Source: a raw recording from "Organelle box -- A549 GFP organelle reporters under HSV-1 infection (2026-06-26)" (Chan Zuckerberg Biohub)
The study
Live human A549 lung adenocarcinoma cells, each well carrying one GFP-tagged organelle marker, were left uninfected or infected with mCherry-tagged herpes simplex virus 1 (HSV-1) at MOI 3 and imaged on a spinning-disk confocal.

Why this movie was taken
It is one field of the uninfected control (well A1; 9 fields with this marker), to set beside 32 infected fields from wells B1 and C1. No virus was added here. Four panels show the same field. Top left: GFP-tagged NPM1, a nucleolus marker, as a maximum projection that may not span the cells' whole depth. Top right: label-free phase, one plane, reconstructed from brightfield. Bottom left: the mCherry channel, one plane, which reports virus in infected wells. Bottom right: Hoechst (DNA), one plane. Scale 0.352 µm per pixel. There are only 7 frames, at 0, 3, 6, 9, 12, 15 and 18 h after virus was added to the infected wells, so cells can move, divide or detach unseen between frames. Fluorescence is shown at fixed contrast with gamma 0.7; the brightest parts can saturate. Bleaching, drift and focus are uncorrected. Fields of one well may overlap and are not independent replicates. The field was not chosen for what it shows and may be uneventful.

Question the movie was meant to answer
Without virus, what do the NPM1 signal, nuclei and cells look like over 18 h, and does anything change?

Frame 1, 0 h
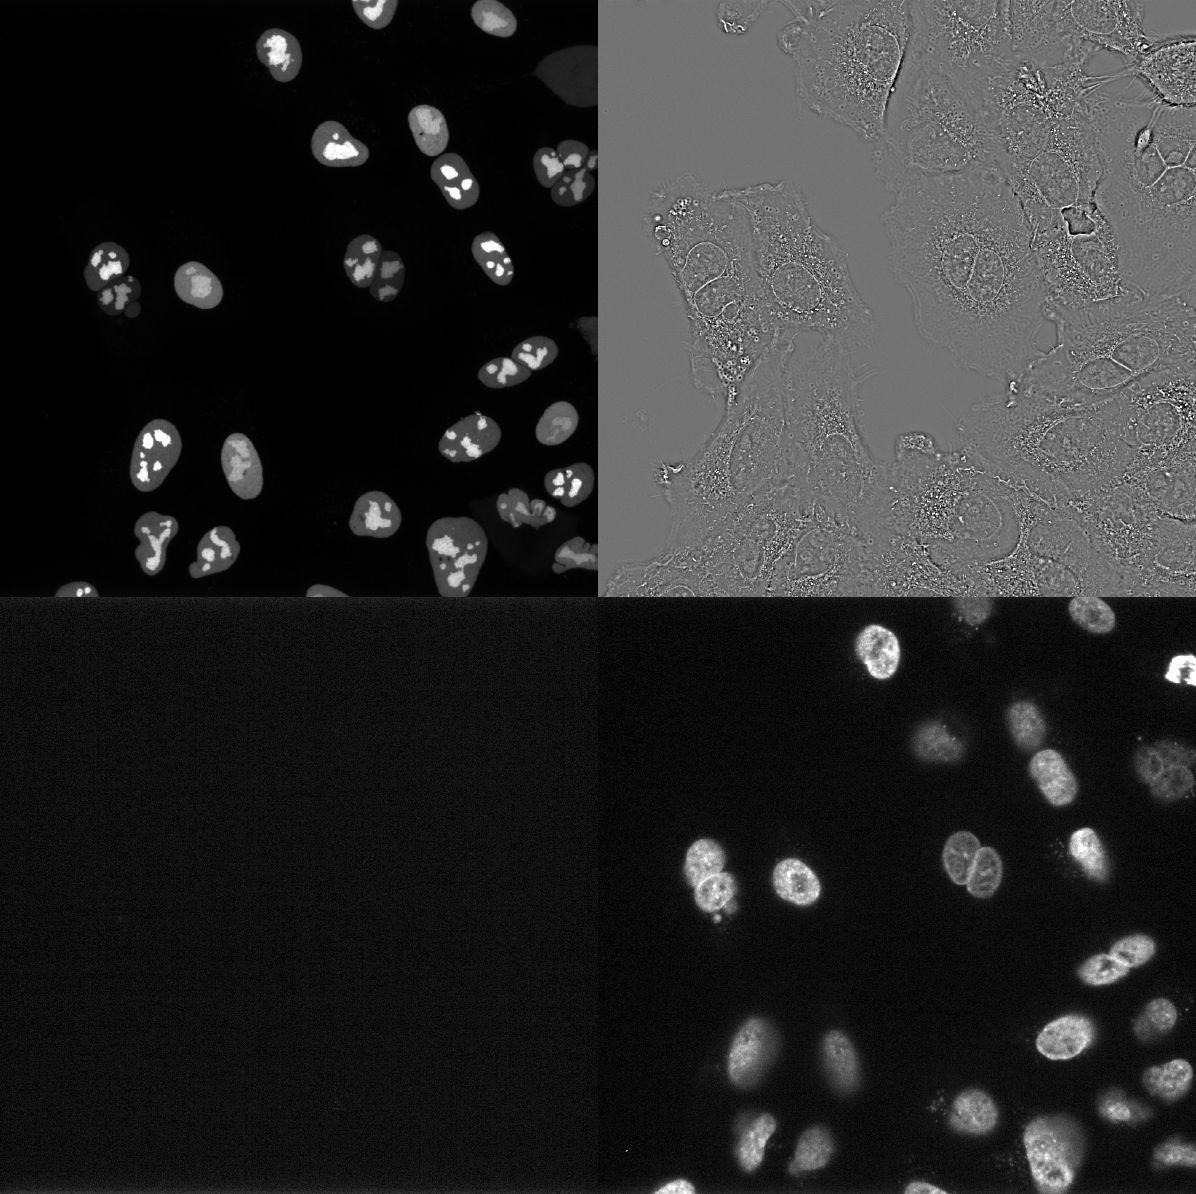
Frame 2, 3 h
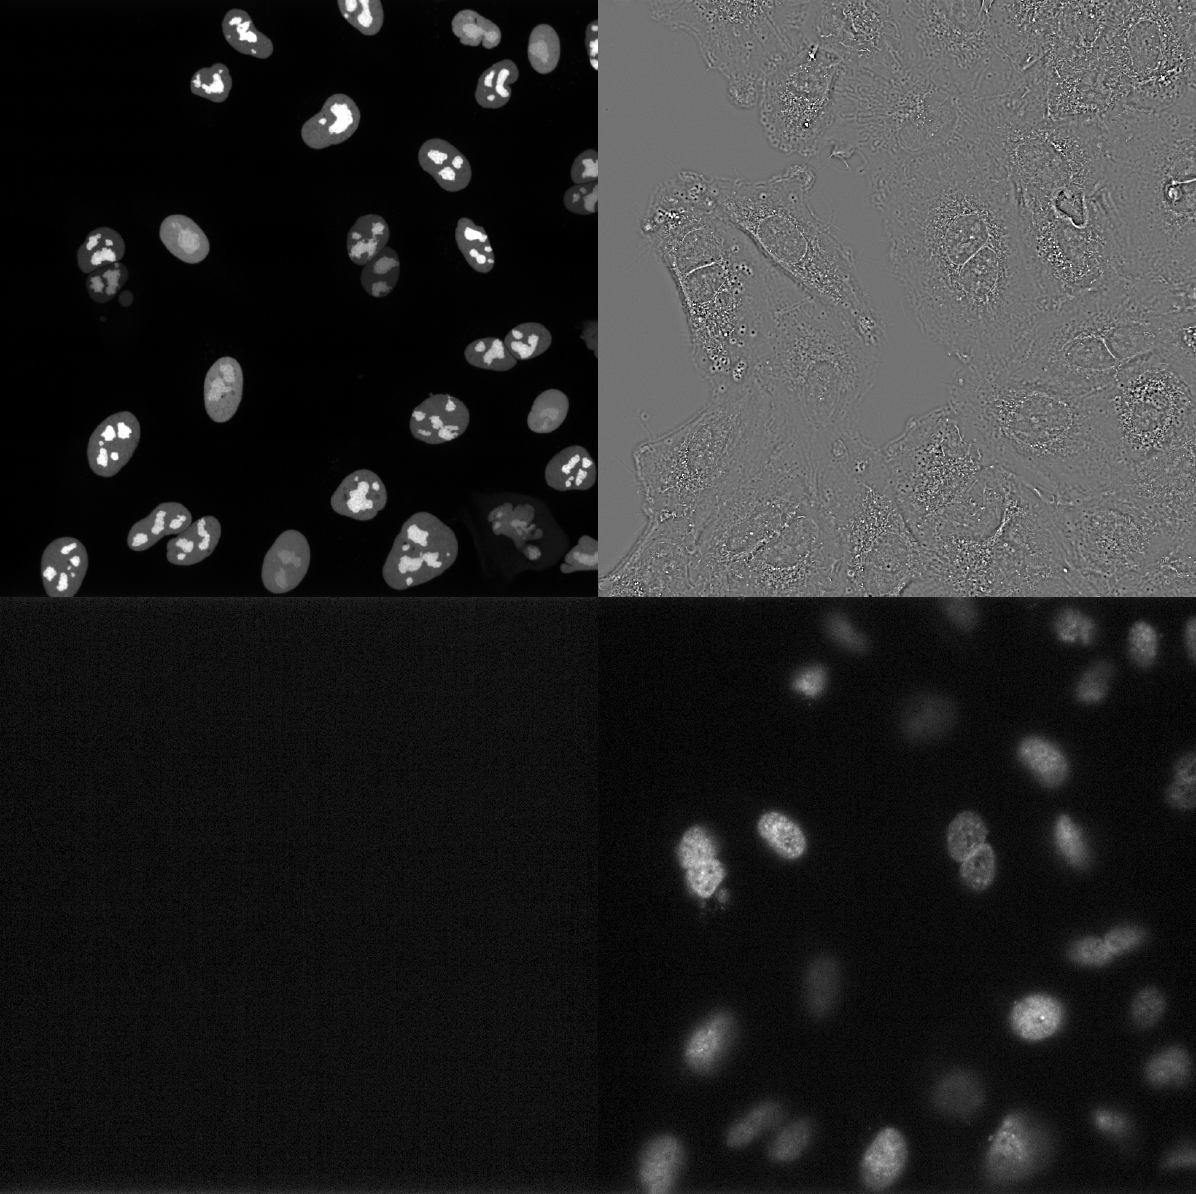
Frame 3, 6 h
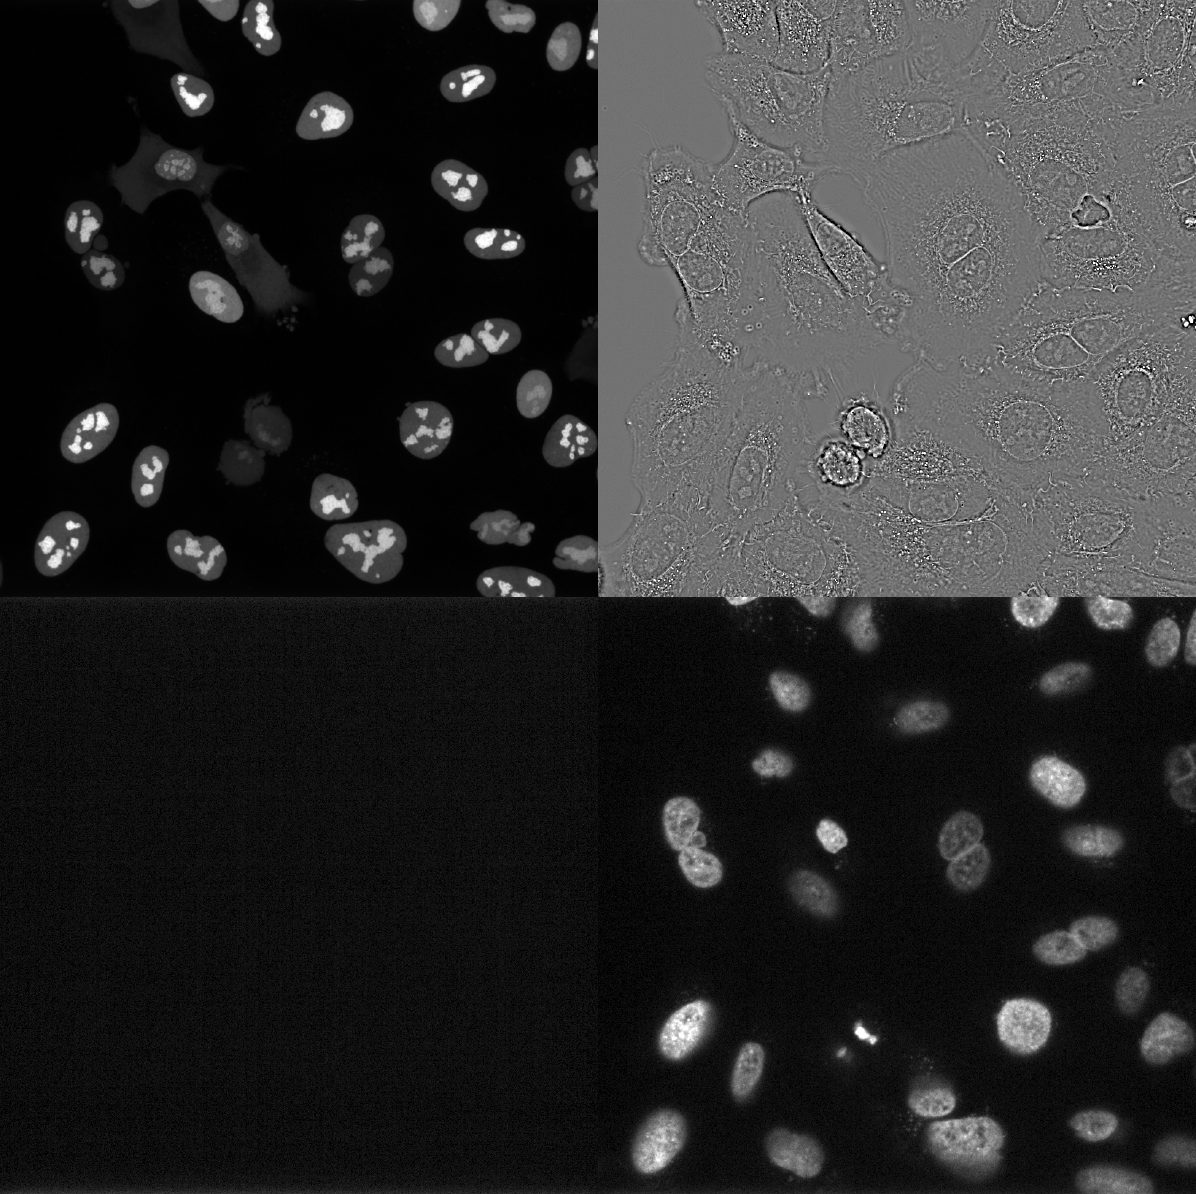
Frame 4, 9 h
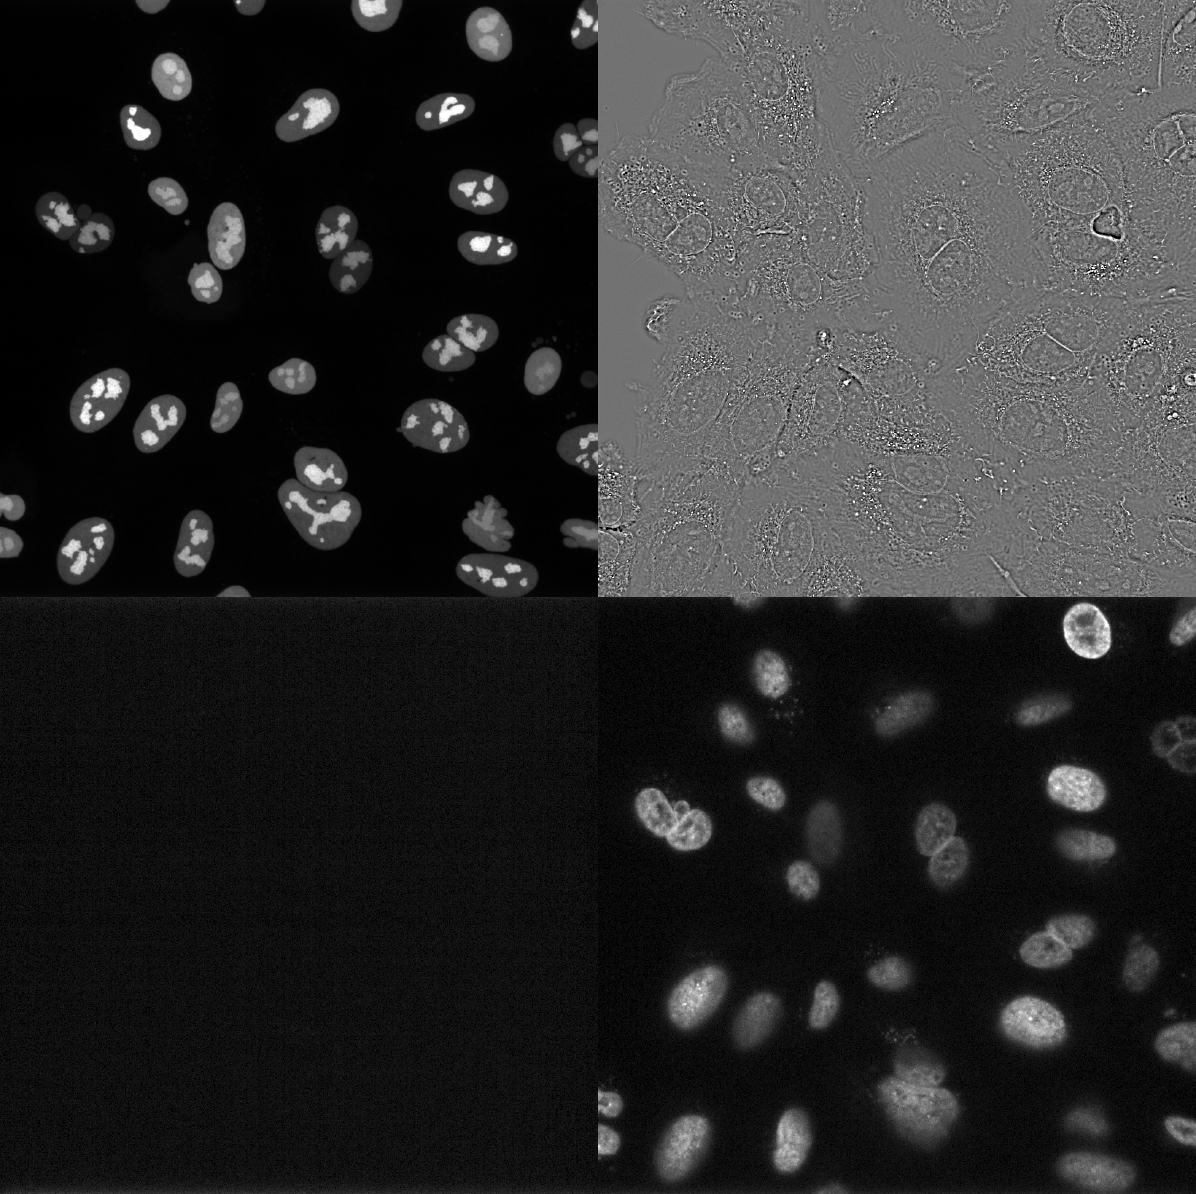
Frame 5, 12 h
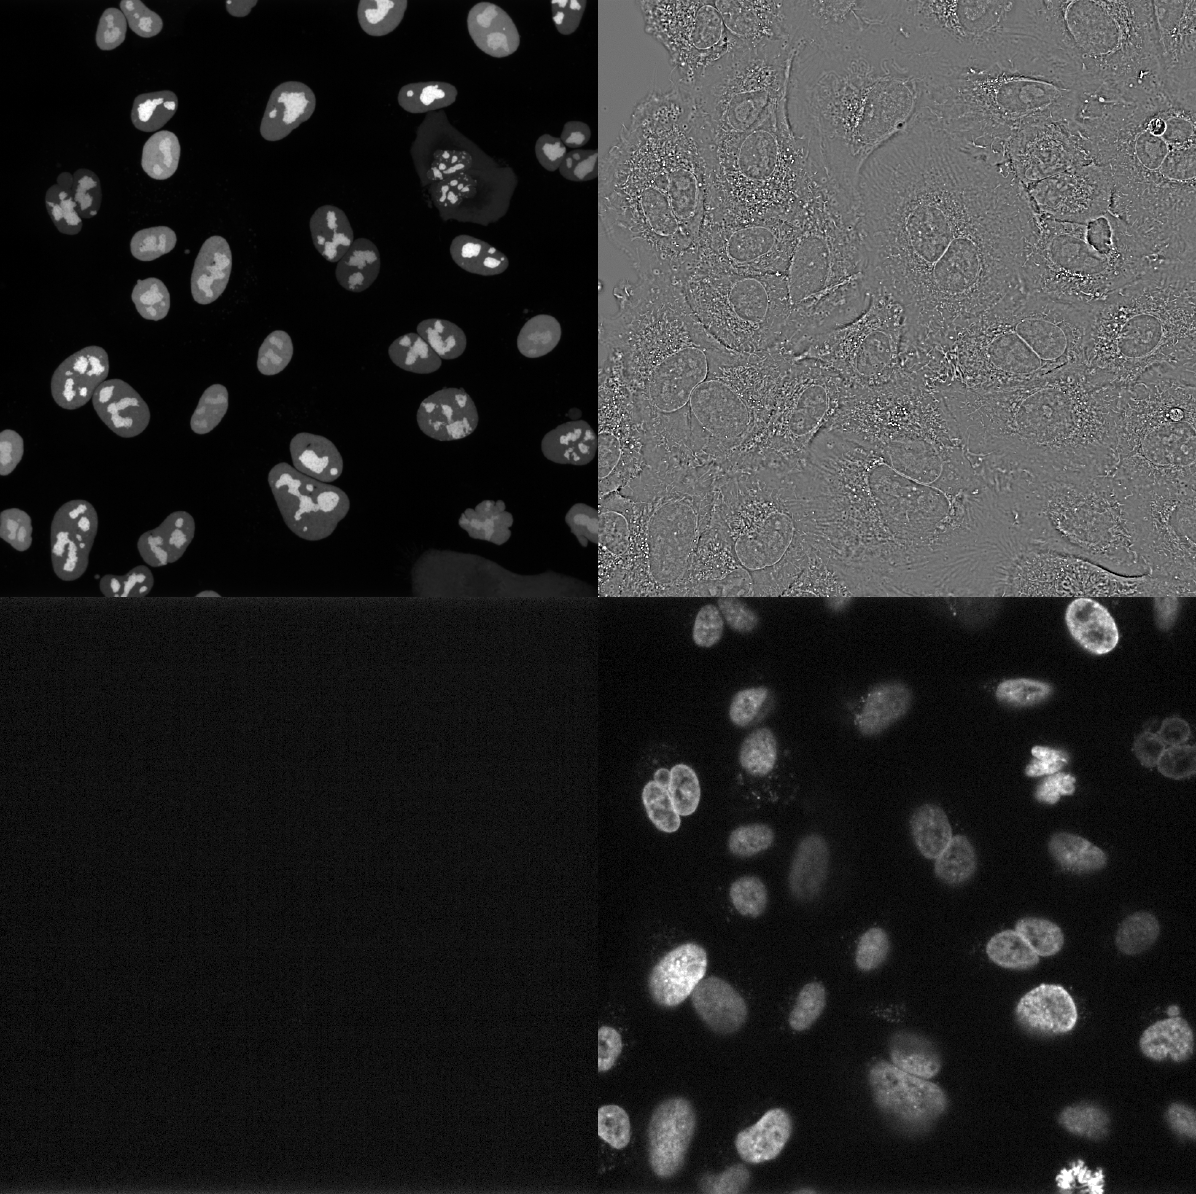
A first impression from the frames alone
NPM1 partition between nucleolus and nucleoplasm looks like a heritable state, shared by sisters and resembling the likely mothers. Seen: some smooth oval nuclei hold a bright nucleoplasmic NPM1 pool with weakly contrasted nucleoli. Others hold very bright nucleoli over dim nucleoplasm. The four daughters of the 6 h divisions keep the bright-pool pattern from 9 to 18 h. The 12 h and 15 h pairs regain high contrast, like their likely mothers. Known: NPM1 partition depends on rRNA supply, phosphorylation, ploidy and expression level, and nucleoli are rebuilt from nothing after each mitosis. Inference: since the structure is dismantled at mitosis, a pattern that returns in both sisters implies a cell-wide memory, such as rDNA activity, NPM1 modification or the ratio of tagged to untagged protein. The earlier measurement of similar total NPM1 argues against simple overexpression. Lineages are inferred across 3 h gaps and bright nucleoli saturate.

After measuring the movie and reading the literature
Two inherited NPM1 patterns, perhaps a mixed line
Tagged NPM1 showed two distinct patterns in uninfected nuclei, packed into nucleoli or spread through the nucleus, and in 30 of 30 readable divisions both daughters settled into the same pattern; a mixed cell line is the likeliest cause but was not tested.

What these movies cannot show comes first: no genotype, no stain for untagged NPM1, and about one division per lineage. The cause of the pattern below is therefore inference.

What is seen is clear. NPM1-GFP takes two forms in these uninfected A549 nuclei: nucleoli about 4.5 times brighter than the nucleoplasm, or only about 1.8 times. The split is bimodal in 687 nucleus-frames from four fields of one well, and remains without saturated nuclei or at matched total GFP or area. It is sharper than the first reader described.

Of 101 tracked nuclei, 92 stayed in one class. The other nine were linking errors, mitotic dips, or two high-class nuclei that drifted below the cut before dividing. In 30 of 30 included divisions both daughters settled in one class, 21 high and 9 low, and 24 of 25 measured mothers lay on their daughters' side of the cut. I chose these pairs with the ratios visible and left out unsettled or badly segmented ones. Pairs called by shared cytoplasmic GFP agreed in 13 of 16; the three exceptions were mis-split binucleate cells. In the main movie the mothers of the 6 h divisions are inferred only. Just after division the classes come close, and then separate within about 3 h.

I favour, at about 74%, a tagged line that mixes genotypes. Both classes are present at 0 h in two separate infected wells, so the mixture is not peculiar to one well. Tagged cells often differ in allele, imprecise integration is common, and the NPM1 C-terminus carries its nucleolar signal. In the low class the ratio is nearly independent of level. Several results do not fit simply. In the high class that proportionality fails, nucleolar area fraction differs slightly, and the ratio is graded and inherited within each class. Those leave room for several sub-clones or for a heritable cell state.

The reader's 'cell-wide memory' is thus right that the pattern is passed on, but a genotype is enough to explain it. Similar total GFP is only approximate, 389 against 511 at 0 h. The GFP is a maximum projection that may miss some depth; raw stacks were unavailable, but projection alone is unlikely to give an inherited two-way split.

The nearest known work is on mixed genotypes in tagged cells (PMC11037917); the two-class NPM1 partition with sister agreement is what I did not find in print. For this dataset, a nucleoplasmic NPM1 pool in an infected cell is not by itself a viral effect. Subcloning, with NPM1 genotyping and staining of untagged NPM1, would decide: clones that breed true with distinct alleles support the mixture, and one clone that regenerates both classes supports a cell state.

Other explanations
1. Bistable non-genetic cell state (rDNA activity, NPM1 modification), the first reader's idea: about 0.14. For: inheritance through mitosis, graded inheritance within classes, small nucleolar area difference. Against: no lasting switch seen. About one division of observation cannot separate it from genotype.
2. Two A549 sub-clones with different nucleolar biology and the same tag: about 0.07. Same predictions here; needs antibody to untagged NPM1.
3. Cell-cycle phase: about 0.01 as cause of the classes. Phase does move K (prophase and early-G1 dips; low-class slope -0.005 log2/h, 81% negative), but both classes divide and return.
4. Expression level: about 0.02 as sole cause. Classes persist at matched total GFP, yet total is not equal: at 0 h low 389, high 511.
5. Imaging or segmentation: about 0.02. The projection may miss part of the depth, and raw stacks were not available to test it; nuclear height could shift K. A persistent, inherited, bimodal split among side-by-side nuclei is hard to get that way, and saturation would lower high K, not create it. Mis-splitting does create false low values in binucleate cells.

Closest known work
Nearest opened: PMC11037917 (passages): split-mNeonGreen iPSC clones have tagged, mutated-tag, indel and wild-type alleles. Same: mixed genotypes among tagged cells. Differs: brightness, not NPM1 or nucleolar partition.
PMC12075812 (opened, passages): imprecise integration is nearly half of integrations at four loci even with NHEJ inhibition; most positive cells still localised as expected. Differs: not NPM1, no lineage.
PMC5838202 (opened, passages): NPM1 has nucleoplasmic and nucleolar pools; the C-terminus carries the nucleolar signal. Differs: no two-class mosaic.
Abstract only, not opened: PMC5133708, stress oxidation moves NPM1 to the nucleoplasm (induced, not inherited); PMC11347172, imaging of nucleolar-nucleoplasmic shuttling; PMC13663732, tyrosine phosphorylation disrupts nucleolar integration.
Left as new: the two-class NPM1 partition with sister agreement in this line. No paper on it was found (searches 9, 10, 27, 31, 32), which is a limited search.

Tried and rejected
Automatic sister calling gave only 77% same class in 47 pairs, because it mixes in strangers and mis-split nuclei; it was replaced by checking divisions by eye, which is not blind. A possible counter-example in field A_1_0 (low mother, high nucleus nearby in the next frame) is explained by a high-class prophase nucleus beside it, but the two low daughters could not both be followed with confidence; that pair counts as low/low on its 12 h values, still early G1. Nine class-crossing tracks were inspected. Saturation, area and total GFP were rejected as sole causes. Field overlap: edge-strip correlation at most 0.68, not a decisive test. Hoechst did not separate the classes; phase texture ratio was 0.96 v 1.07, not tested statistically.

